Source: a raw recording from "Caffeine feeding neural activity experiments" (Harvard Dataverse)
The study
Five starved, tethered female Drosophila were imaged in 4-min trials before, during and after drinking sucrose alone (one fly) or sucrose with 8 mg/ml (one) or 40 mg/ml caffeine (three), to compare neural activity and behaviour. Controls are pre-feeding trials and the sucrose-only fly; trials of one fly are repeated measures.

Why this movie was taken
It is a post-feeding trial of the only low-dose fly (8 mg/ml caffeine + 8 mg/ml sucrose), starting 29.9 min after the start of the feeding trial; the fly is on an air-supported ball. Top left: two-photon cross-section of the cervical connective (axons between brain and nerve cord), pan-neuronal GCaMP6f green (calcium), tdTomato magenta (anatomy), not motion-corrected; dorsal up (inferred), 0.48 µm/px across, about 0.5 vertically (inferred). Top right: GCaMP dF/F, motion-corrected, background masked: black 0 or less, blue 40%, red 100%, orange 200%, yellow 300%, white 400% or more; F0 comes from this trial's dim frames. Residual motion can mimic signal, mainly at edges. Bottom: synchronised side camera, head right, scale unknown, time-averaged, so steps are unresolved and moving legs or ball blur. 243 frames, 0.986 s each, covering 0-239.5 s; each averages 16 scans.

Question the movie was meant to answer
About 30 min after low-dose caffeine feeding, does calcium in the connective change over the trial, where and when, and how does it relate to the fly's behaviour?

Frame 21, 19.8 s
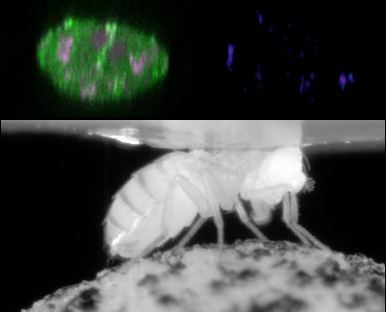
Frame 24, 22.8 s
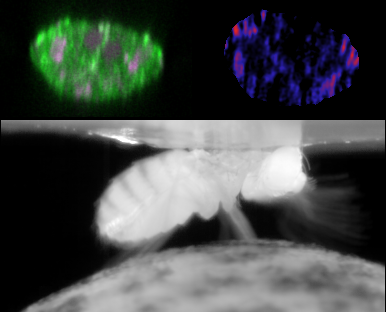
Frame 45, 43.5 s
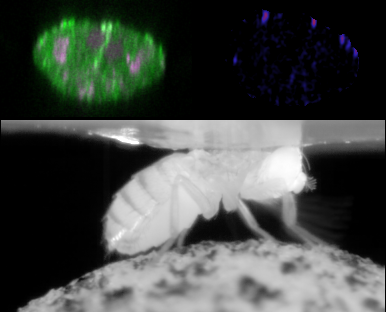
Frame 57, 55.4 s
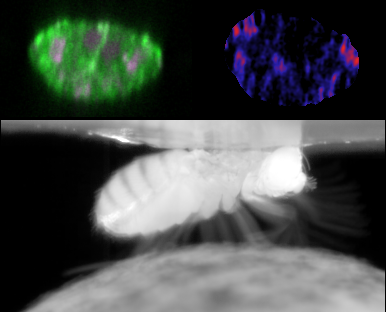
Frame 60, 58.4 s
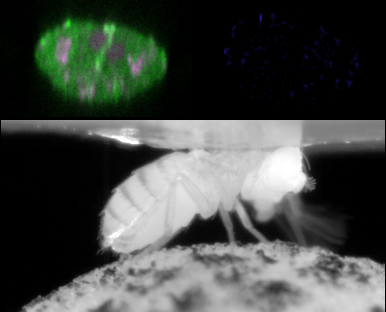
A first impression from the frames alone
The same two small foci stay lit whenever the whole fly is still, and are missing when only a foreleg sweeps. Seen: at 19.8, 129.6, 143.5 and 232.6 s the fly stands with all legs sharp and planted. Nearly all axons are dark, but small foci recur at the same mid-lateral spot on one flank and the same ventrolateral spot on the opposite side. A similar pair appears at 5.9 s, when leg movement is slight. In pauses where a foreleg still sweeps (26.7, 58.4, 218.7, 226.6 s) the pair is absent or not distinct. The proboscis is out in the four stillest frames, but it is also extending at 58.4 s without the pair and is not obviously out at 5.9 s, so planted forelegs fit at least as well. The notes treated these only as rim leftovers. Inference: they could be axons tonically active in quiet stance (leg load, posture or a rest state) that stop when a foreleg lifts. Established: some ascending neurons encode resting. The main alternative is that full stillness puts the connective in one repeatable position that motion correction leaves slightly misaligned, giving fixed edge signal.

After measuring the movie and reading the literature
Paired flank spots brighten when forelegs are down
In one fly's neck nerve bundle, two small spots on opposite flanks brightened together in 9 of 12 pauses with the front legs down and in only 1 of 43 frames where a front leg swept, but the tissue also shifts when the legs are down, so nerve activity is likely and not proven.

First what is missing. The connective shifts sideways by about 1 um between planted and sweeping forelegs, and that shift predicts the signal well (r=-0.72 within still frames). Only nine planted frames could be matched in position to sweeping frames; planted was higher in four. Non-rigid ratio imaging was not completed. So nerve activity is the likelier reading, not a proven one.

What is seen: most of the connective brightens when this fly walks. Two small spots do the reverse, one on the left flank and one lower on the right. They recur at the same places, rise and fall together (r=0.94), and are the two largest features in a whole-tissue map of planted minus sweeping still frames. In this movie the pair is on in 9 of 12 planted pauses (16 of 23 frames) and in 1 of 43 frames with the ball still and a foreleg sweeping (shift test P=0.0044, its floor). Inside single pauses it comes on as the foreleg goes down, at 60-61, 130-131, 144-146 and 234-236. It also appears with partly moving legs, is dark in three planted pauses, and fades over the longest pause, so neither "always" nor "tonic" holds.

For calcium: GCaMP rises 32% and 42% at the spots while tdTomato rises 0% and 15%, and both flanks gain together, unlike a plain sideways slide. Against: planted state adds almost nothing once displacement and tdTomato are modelled; at the right spot GCaMP and tdTomato correlate at 0.77; and the left spot's neighbourhood maximum does not rise (127 vs 132). Averaging 16 scans could also blur the spots during movement. I put motion-type artefact at about one in three.

A second, sucrose-only fly has a similar lateral pair in both its movies (r=0.85 and 0.81), on in 13 of 81 and 16 of 58 planted frames against 1 of 20 and 0 of 11 sweeping, with a weaker displacement link. Caffeine is therefore not needed. But only about 13 of its 56 planted runs are on, so foreleg planting is at best permissive. That is two flies; the two high-caffeine movies were not fair tests.

The source text mentions no such pair. The nearest paper opened, PMC9605690, reports rest-encoding descending axons at the lateral extremities of the connective; PMC10076225 reports rest-encoding ascending neurons. What remains new is the planted-versus-sweeping contrast inside a pause, mainly from one fly. Cell identity and cause are untested.

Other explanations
1. Residual motion or deformation (about 35%). For: the displacement results, left-spot maximum and right-spot tdTomato correlation above; dorsolateral rim spots fade as the pair appears. Against: same sign on both flanks; flat tdTomato at the left spot; in the sucrose 15 min movie lateral shift is alike on and off (-0.23 vs 0.21) and displacement explains R2 0.13-0.30. Non-rigid symmetric deformation is not excluded.
2. Projection/averaging. Each frame averages 16 scans, so movement inside a frame could blur small spots and make them look absent in sweeping or walking. Untested; it would not readily explain dark planted frames. F0 from dim frames and clipping at 0 set the size, not the timing. The still frames shown to the first reader were an excerpt; all 243 were used here. Included in the 35%.
3. Caffeine effect: a similar pair occurs in the sucrose-only fly. Below 5%.
4. Noise or threshold: L-R r=0.94 and fixed position. Below 1%.
Not exclusive with calcium: proboscis extension as the correlate. It is out in most of the stillest frames, but out with the pair dark at 60 and 129-130, and in the sucrose fly in with the pair on at 26-27 and out with it dark at 133-136. Cell identity such as BRK halting neurons, active in ball-pushing and grooming, cannot be tested here.

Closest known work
Nearest: PMC9605690 (opened). Descending-neuron population imaging in the cervical connective; a few DNs encode resting, "located medially, close to the giant fibers, as well as in the lateral extremities of the connective", in less consistent places across flies; the authors suggest suppression of other behaviours or tonic muscle tone. Same: structure, lateral location, rest. Differs: DNs only. What is left as new is the contrast between foreleg planted and foreleg sweeping inside a pause, which I did not see in the passages read.
PMC10076225 (opened): rest-encoding ascending neurons (SS27485), proposed to be tonically active and inhibited by joint movement, or to hold posture. Sparse lines; connective position not compared here.
PMC11446846 (opened): BRK ascending neurons arrest stepping in stance; active in ball-pushing and grooming such as front-leg rubs, not specifically quiet stance.
PMC6197219 (opened): pan-neuronal coronal connective imaging and the registration method; no such pair in the passages read.
PMC9411199 (opened): source paper, not reported.

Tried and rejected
- First raw-registration script failed on a version error; redone as rigid registration on tdTomato. Non-rigid registration of raw frames was not completed, and is the main missing test.
- Displacement-matched comparison: 9 frames against sweeping, inconclusive and leaning against; 20 against any unplanted frame, in favour.
- Leg sharpness alone mixes sweeping with stance; replaced by ball sharpness plus a foreleg sweep zone with percentile thresholds, which may misclassify frames such as 39 and 45.
- Whole-trial regression on stillness is no better than on displacement.
- "Always on when still" fails: 3 of 12 pauses dark in main and most dark in the sucrose fly.
- High-caffeine maps are dominated by diffuse activity or a wave.
- That the unequal heights of the two spots are section tilt was judged by eye, not measured.
- Within-frame averaging blur and this fly's pre-feeding trials: not tested.

